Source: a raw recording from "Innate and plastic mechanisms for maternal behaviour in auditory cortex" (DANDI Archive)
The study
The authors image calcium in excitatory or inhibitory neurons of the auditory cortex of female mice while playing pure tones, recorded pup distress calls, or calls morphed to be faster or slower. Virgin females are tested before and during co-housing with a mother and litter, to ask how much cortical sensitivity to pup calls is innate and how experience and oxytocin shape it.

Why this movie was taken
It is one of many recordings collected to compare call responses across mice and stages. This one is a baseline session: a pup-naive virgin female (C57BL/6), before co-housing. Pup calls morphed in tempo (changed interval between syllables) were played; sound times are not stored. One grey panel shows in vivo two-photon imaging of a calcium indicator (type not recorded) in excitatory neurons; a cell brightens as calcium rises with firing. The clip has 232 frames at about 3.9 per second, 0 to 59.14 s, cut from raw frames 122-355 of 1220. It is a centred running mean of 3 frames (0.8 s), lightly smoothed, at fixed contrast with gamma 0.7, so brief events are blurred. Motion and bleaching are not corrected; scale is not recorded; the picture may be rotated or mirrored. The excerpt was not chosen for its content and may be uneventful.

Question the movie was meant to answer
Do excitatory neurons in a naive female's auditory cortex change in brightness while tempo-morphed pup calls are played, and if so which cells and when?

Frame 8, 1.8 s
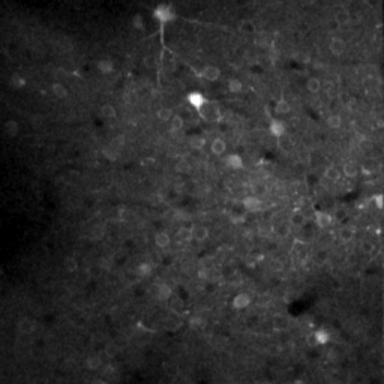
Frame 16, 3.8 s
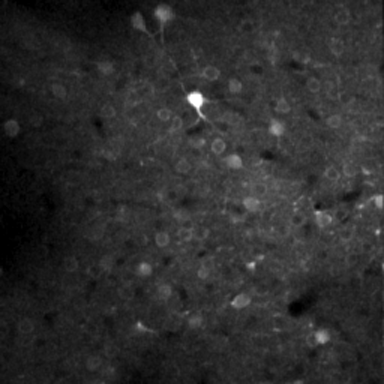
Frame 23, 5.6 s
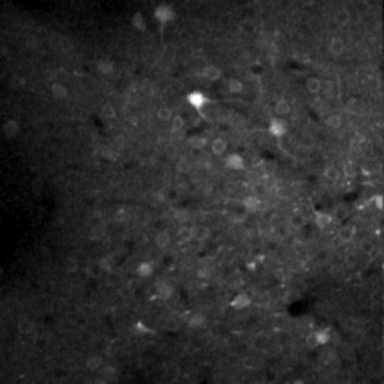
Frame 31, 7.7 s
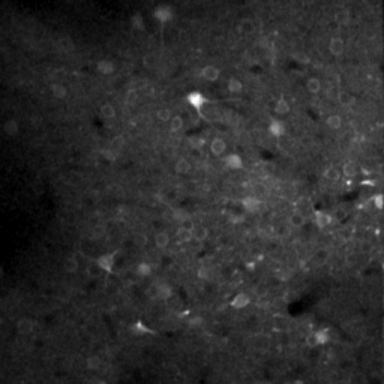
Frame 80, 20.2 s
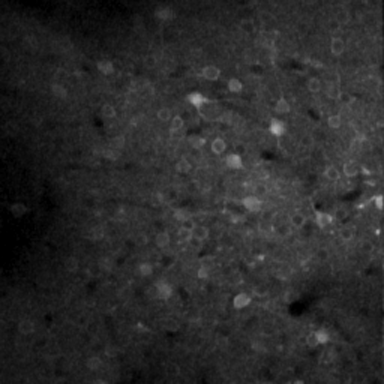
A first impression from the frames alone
Neuropil surges recur with few local somata firing, and different surges seem to recruit different fine structures. Frames and earlier measurements: fine neurites and haze brighten broadly near 2.3, 14.8, 18.2, 37.1 and 48.6 s, almost nothing dims, and most ring-shaped somata hold steady. New detail: the early surges light the wedge and the lower tapered structure. Those at 15.1, 37.1 and 48.9 s instead show a small pair of puncta at about the same left-middle place (also faint at 42.2 s), and the wedge is not prominent at 15.1 or 37.1 s. Established: neuropil signal pools local dendrites and axons, including input from outside the plane. Inference: the surges may be distinct input patterns, for example different calls or tempos or different brain states, that inhibition keeps mostly below somatic threshold.

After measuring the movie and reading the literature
Brain background flashes recruit overlapping but varying fibres
In one mouse played pup calls, the fine network between auditory cortex cells brightened every few seconds with partly different small structures each time; one of 38 well-separated pairs of flashes shared more members than chance, but the flash types first proposed do not hold and their link to the calls is untested.

What cannot be tested comes first: sound times are not stored, there is no silent session, pupil, running or calcium-independent channel, and the source paper could not be opened. Calls, tempo, arousal and inhibition therefore stay open as causes.

The tissue does brighten in surges. All five named ones are real, with neuropil rising 10-22 % at 2.3, 14.8, 18.2, 37.1 and 48.6 s. About half the field rises and 3-10 % falls. They do not follow lateral motion here, though in two other mice motion may contribute. Smaller surges lie between. Between 1 and 9 of 80 somata join, against 4 in an ordinary window.

The proposed division fails. The paired puncta are a real structure, but light 4 of the 5 surges, including the first, and also moments outside them. The taper joins the same four, fading with time. Only the spot I took to be the wedge behaves differently, peaking at 2.8, 4.9, 9.0 and 33.3 s.

Is there structure beyond these examples? I followed 100 fine units and compared surge membership with a null that keeps how often each unit and how many units take part. Of 38 pairs more than 10 s apart, 1 exceeded chance after correction: 37.1 with 48.6 s share 8 units where about 3 were expected (p = 0.004; without arbor-like units 5 against 1.4-1.8, p = 0.02-0.048). A second recording of the same field gave 2 of 34. The co-housed recording gave 1 of 56, and none without arbor-like units; NV37 gave 0 of 24, and NV58 and NV39 showed nothing with few units. So recurrence is seen in one of four mice. Against even that, the overall test for the five surges ranges from p = 0.005 to about 0.2 with the choice of ROIs and threshold. Strong planted classes were detected 14 times in 15, weaker ones 6 in 15.

The running mean blurs timing but cannot make surges 11 s apart share members. The short excerpt limits the counts, and a slow axial shift cannot be excluded.

The best reading (inference, about 65 %) is common network drive with variable participation. Nearest is PMC5519560: coherent, state-dependent neuropil in visual cortex; PMC12685297 reports changing ensembles of auditory somata. What remains new is small: the single fine structures taking part, and rare recurring pairs in one mouse. The deciding test is the full recording with sound times: membership should repeat more with the same call than with different calls.

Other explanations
1. A few recurring input ensembles: about 25 %. For: 1 of 38 pairs here and 2 of 34 in the next recording, surviving removal of arbor-like units. Against: 37 of 38 pairs do not show it; overall p depends on analysis choices (0.005 to 0.2); 0 of 3 other mice. Sensitivity: planted 10-fold class preference was found 14/15, 4-fold 6/15, none 0/15, so modest classes could be missed.
2. Arbors of one or two neurons counted as an ensemble: a likely contributor to either reading. For: correlated ROI groups follow dendrites; without them the co-housed movie's pair vanishes and the main pair weakens. Against: the main pair keeps p = 0.02-0.048. Branches of one cell correlated below 0.6 would escape the merging.
3. Axial motion changing what is in focus: about 7 % as main cause. For: lateral jitter grows after 30 s, the focus proxy drifts from 0.936 to 0.92, and the recurring pair lies in that later part. Against: puncta rise and fall within a second or two at quiet and moving times alike.
4. Different calls or tempos: untestable; neuropil autocorrelation had no strong period (0.15 or less), which neither supports nor excludes sound driving.
5. Brain state: untestable here.
6. Inhibition keeping somata subthreshold: untestable; input from outside the plane and low somatic sensitivity fit equally.

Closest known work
Nearest opened: PMC5519560 (mouse V1, OGB and GCaMP6s). Same: neuropil modulations coherent over at least 200 um, more than somata, and state-dependent. Differs: visual cortex, averaged patches. Left as new: resolving which single fine structures join each surge, and one or two recurring pairs, in one mouse.
PMC12685297 (opened; mouse auditory cortex): repeats of the same sound activate differing ensembles. Same: membership varies by event. Differs: somata, known sounds.
PMC9950142 (opened): two-photon neuropil follows LFP and slow oscillation. Differs: bulk signal, anaesthesia.
PMC5614559 (opened): neighbouring thalamocortical boutons in auditory cortex differ in tuning. Differs: labelled thalamic axons, tones, anaesthesia.
PMC6664352 (opened): review; boutons report afferent activity, somatic traces carry neuropil contamination.
PMC5955878 (abstract only): single-unit participation in synchronous events fluctuates; stargazer seizures, so another state.

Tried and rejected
Lateral motion as cause of surges in this movie: r about 0. Two classes marked by taper and puncta: rejected. Residual-correlation tests gave p < 0.05 for overall structure but mix surges with single-neuron dendritic flashes (50.9, 55.6 s), so row-and-column-preserving swaps replaced them. Patterns do not carry over between recordings: mean residual similarity -0.09. My earlier statement that the first surge holds two thirds or more of every other surge's members holds only for pooled ROIs; main-only it is 28 of 53. Alignment of the co-housed movie failed (r = -0.13), so it was tested alone. A check returned nothing and was rerun as a check. Processing: the 3-frame running mean and smoothing blur timing and could merge events under 1 s apart, but cannot create shared membership 11.5 s apart; fixed contrast clips few pixels; the excerpt (232 of 1220 frames) limits the number of surges and could have hidden or favoured a pair; ROIs were chosen for activity in the same clip, which inflates counts of active units but not the rate-preserving comparison. Searches found no published surge classes by neurite.

